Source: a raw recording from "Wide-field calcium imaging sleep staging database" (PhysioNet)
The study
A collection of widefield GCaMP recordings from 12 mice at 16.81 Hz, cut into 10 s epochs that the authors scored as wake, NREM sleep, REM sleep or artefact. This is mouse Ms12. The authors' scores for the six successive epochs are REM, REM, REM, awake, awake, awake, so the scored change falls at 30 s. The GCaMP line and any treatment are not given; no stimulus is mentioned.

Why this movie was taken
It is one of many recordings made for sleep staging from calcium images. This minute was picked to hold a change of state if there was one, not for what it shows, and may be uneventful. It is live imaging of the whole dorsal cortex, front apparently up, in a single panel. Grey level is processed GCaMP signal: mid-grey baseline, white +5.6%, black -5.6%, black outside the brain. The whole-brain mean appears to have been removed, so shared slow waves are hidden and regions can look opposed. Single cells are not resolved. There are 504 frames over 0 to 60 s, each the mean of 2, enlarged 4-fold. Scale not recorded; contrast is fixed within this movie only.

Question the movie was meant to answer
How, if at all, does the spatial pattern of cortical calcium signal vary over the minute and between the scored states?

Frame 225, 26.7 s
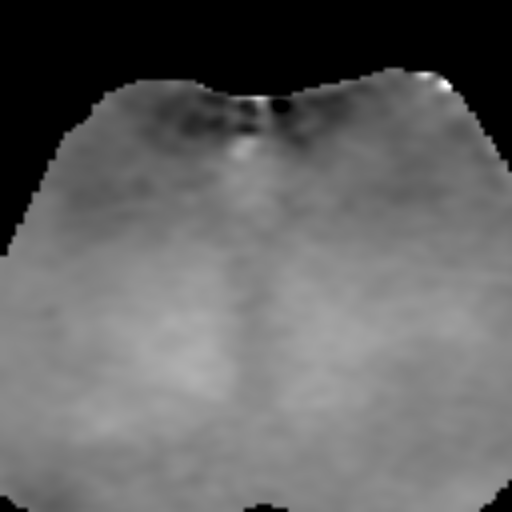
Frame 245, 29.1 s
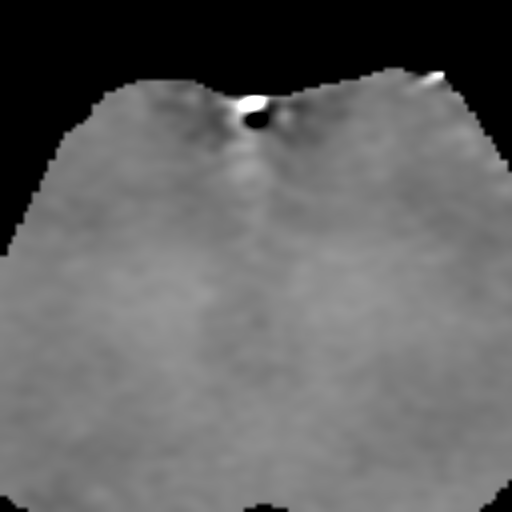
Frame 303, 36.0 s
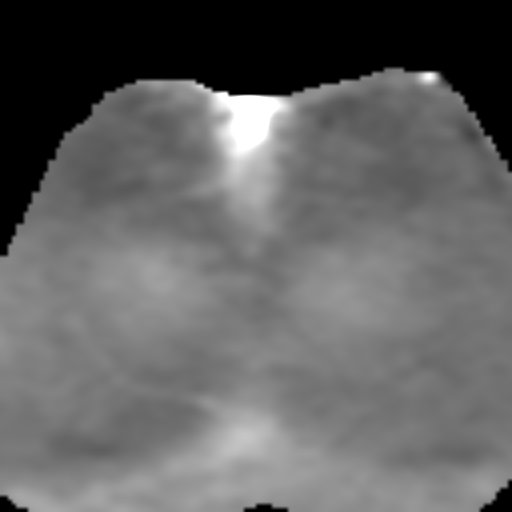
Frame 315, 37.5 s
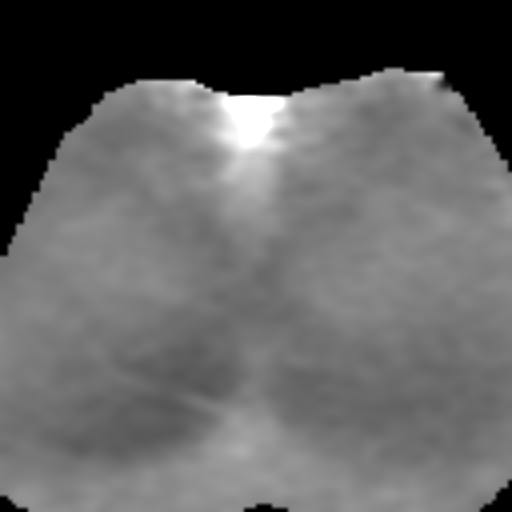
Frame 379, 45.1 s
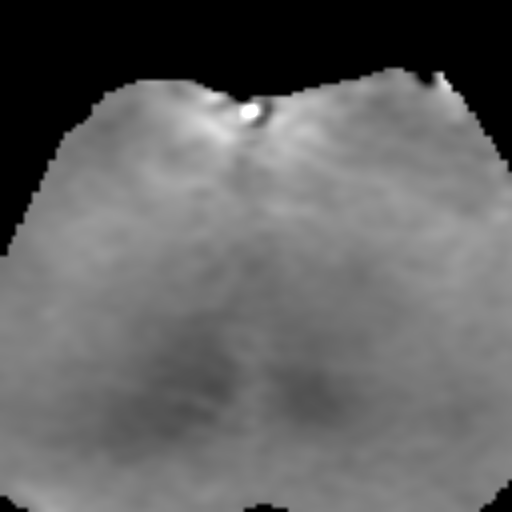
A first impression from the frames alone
The REM layout dissolves into a nearly flat map for about 5 s before the opposite waking layout appears in two steps. Seen: the raised posterior cortex fades by 29.1 s and the map has little regional contrast at about 30-34 s. Retrosplenial cortex then drops at 36-37 s and again at about 42.5-44 s, ending as a persistent low. The REM pattern therefore does not switch directly to the waking one. Established: ascending arousal systems need not change together, and scoring uses 10 s epochs. Inference: REM drive to posterior cortex may be withdrawn first, with a later arousal or movement event setting the waking pattern, so the flat interval could be a brief intermediate state. It could also be ordinary late REM or quiet wake, and mean removal hides any shared change.

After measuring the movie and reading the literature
A pause between dreaming-sleep and waking brain maps
As one mouse went from REM sleep to waking, its cortical calcium map faded, stayed weakly patterned for about six seconds and then changed to the waking layout in two steps, but so weak a spell is no more than slow drift of the map would often give, so a special in-between state is not shown.

The main test goes against the reading. In 1 of 1 REM-to-wake transition there is a weakly patterned spell, but phase-randomised versions of the same movie produce one as deep in 44% of 300 runs, and 2 of 5 other movies have a flat, slow spell away from any REM-to-wake change. The pause is real in the pixels; that it is a state is not supported. Alignment to EEG/EMG, the raw global mean and image shift could not be tested.

What is seen: the raised posterior cortex of scored REM surges at 19-27 s and fades at 27-28 s. At 30-34 s contrast is the lowest of the minute (4-s mean 0.325%, against at least 0.524% in earlier REM and 0.455% in later wake), and the map changes slowly. Retrosplenial signal then falls at 36.0 s and again at 42.7 s, in both hemispheres. Two steps fit better than one smooth fall (rms 0.094 against 0.15).

Processing could have made part of this. Zero is set by the authors' baseline and the whole-brain mean appears removed. With the midpoint between REM and wake maps as zero, the spell is no longer a special minimum, and opposite REM and wake layouts are favoured by mean subtraction. One minute chosen to hold a state change also exaggerates how striking it looks. Low map speed does not depend on a fixed baseline, and a mixture of REM and wake maps explains only 23% of the weak map, so zero-crossing is not the whole story.

The best account is ordinary: a burst of REM activation ends, slow drift brings the map near zero, and waking sets the opposite layout. Transient posterior activation, higher in phasic REM, is published in mouse widefield imaging (PMC9653484). I infer waking at about 35-36 s, because the anterior midline brightens at 35.2 s and vessel lines appear, and vessels are known to constrict on waking from REM (PMC7758068; a check, PMC9941497). Against this, the midline sign is inconsistent in other movies, the weak map is as near to 37-42 s as to REM, its low speed resembles wake, and the authors scored wake from 30 s. Late REM and quiet wake are therefore not separated.

The source paper was not found. Left as new is one example of a fade and a two-step change, with cause untested, in one mouse.

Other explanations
1. Quiet wake from about 28-30 s, then movement at 35-36 s. FOR: scored wake from 30 s; wake-like low map speed; bilateral somatosensory bump peaking near 34.8 s. AGAINST: correlation with wake map -0.45/-0.25, with REM 0.45-0.56, though these depend on the baseline. Probability 0.2.
2. Pure zero-crossing of the baseline. FOR: midpoint reference removes the special minimum; SD follows |RS-frontal| at r = 0.97, a near-tautology since these regions make most of the contrast. AGAINST: low map speed, which no fixed baseline changes, and only 23% mixture. As full account 0.08; as contributor, likely.
3. True intermediate state, REM drive withdrawn before waking drive arrives. FOR: slow, repeatable weak map. AGAINST: 1 event; surrogates 44%; 2 of 5 other movies. Probability 0.05.
4. Blood-volume or motion residue makes the steps. FOR: midline r = -0.78 with RS, vessels visible at 36 s. AGAINST: midline brightening decays by about 55 s while RS stays low; no frame-difference spike at 35-36 s (0.32 vs 0.53 at 19 s). As main cause 0.07; as contributor to step 1, plausible and untested.

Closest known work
NEAREST, PMC9653484 (opened, passages): mouse widefield calcium with global signal removed; retrosplenial/visual activation dominates REM, motor cortex opposite, REM component transient and greater in phasic REM; the legend of Fig. 6d describes an example of it before and after a REM bout. Differs: passages found analyse NREM-to-REM and post-REM NREM, not the seconds around REM-to-wake. Left as new: one example of a fade, a weak spell and a two-step change at REM-to-wake.
PMC7758068 (opened, passages): REM-to-wake; arterioles constrict within a few seconds. Differs: no calcium map.
PMC9941497 (opened, passages): arteries dilate in REM, constrict on awakening. Differs: single vessels.
PMC12459234 (opened, passages): human EEG; awakening changes ordered front to back, REM included. Differs: human EEG; no flat interval in passages read.
PMC13474266 (opened, passages): mouse EEG/EMG intermediate states; too few stable REM-to-wake transitions to include. Differs: no imaging.
PMC13270127 (not opened; search opening only): brainstem trajectories into REM.

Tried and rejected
Repeated frames: none. Saturation inside the mask: none. One-hemisphere effect: rejected. One sigmoid or delayed exponential instead of two steps: fit worse. Fast fluctuations (1-3.8 Hz) as a state marker: uninformative. Regional order of fade: within about 1 s, too noisy. Half-times at step 1 for frontal, somatosensory and posterior midline were discarded, as values before and after are too alike. Withdrawn from my first draft: that the flat map clearly leans to REM (distances do not support it), and the REM-wake anticorrelation as evidence, since removing a temporal mean favours opposite signs. Not testable: image shift, global mean, EEG/EMG timing.

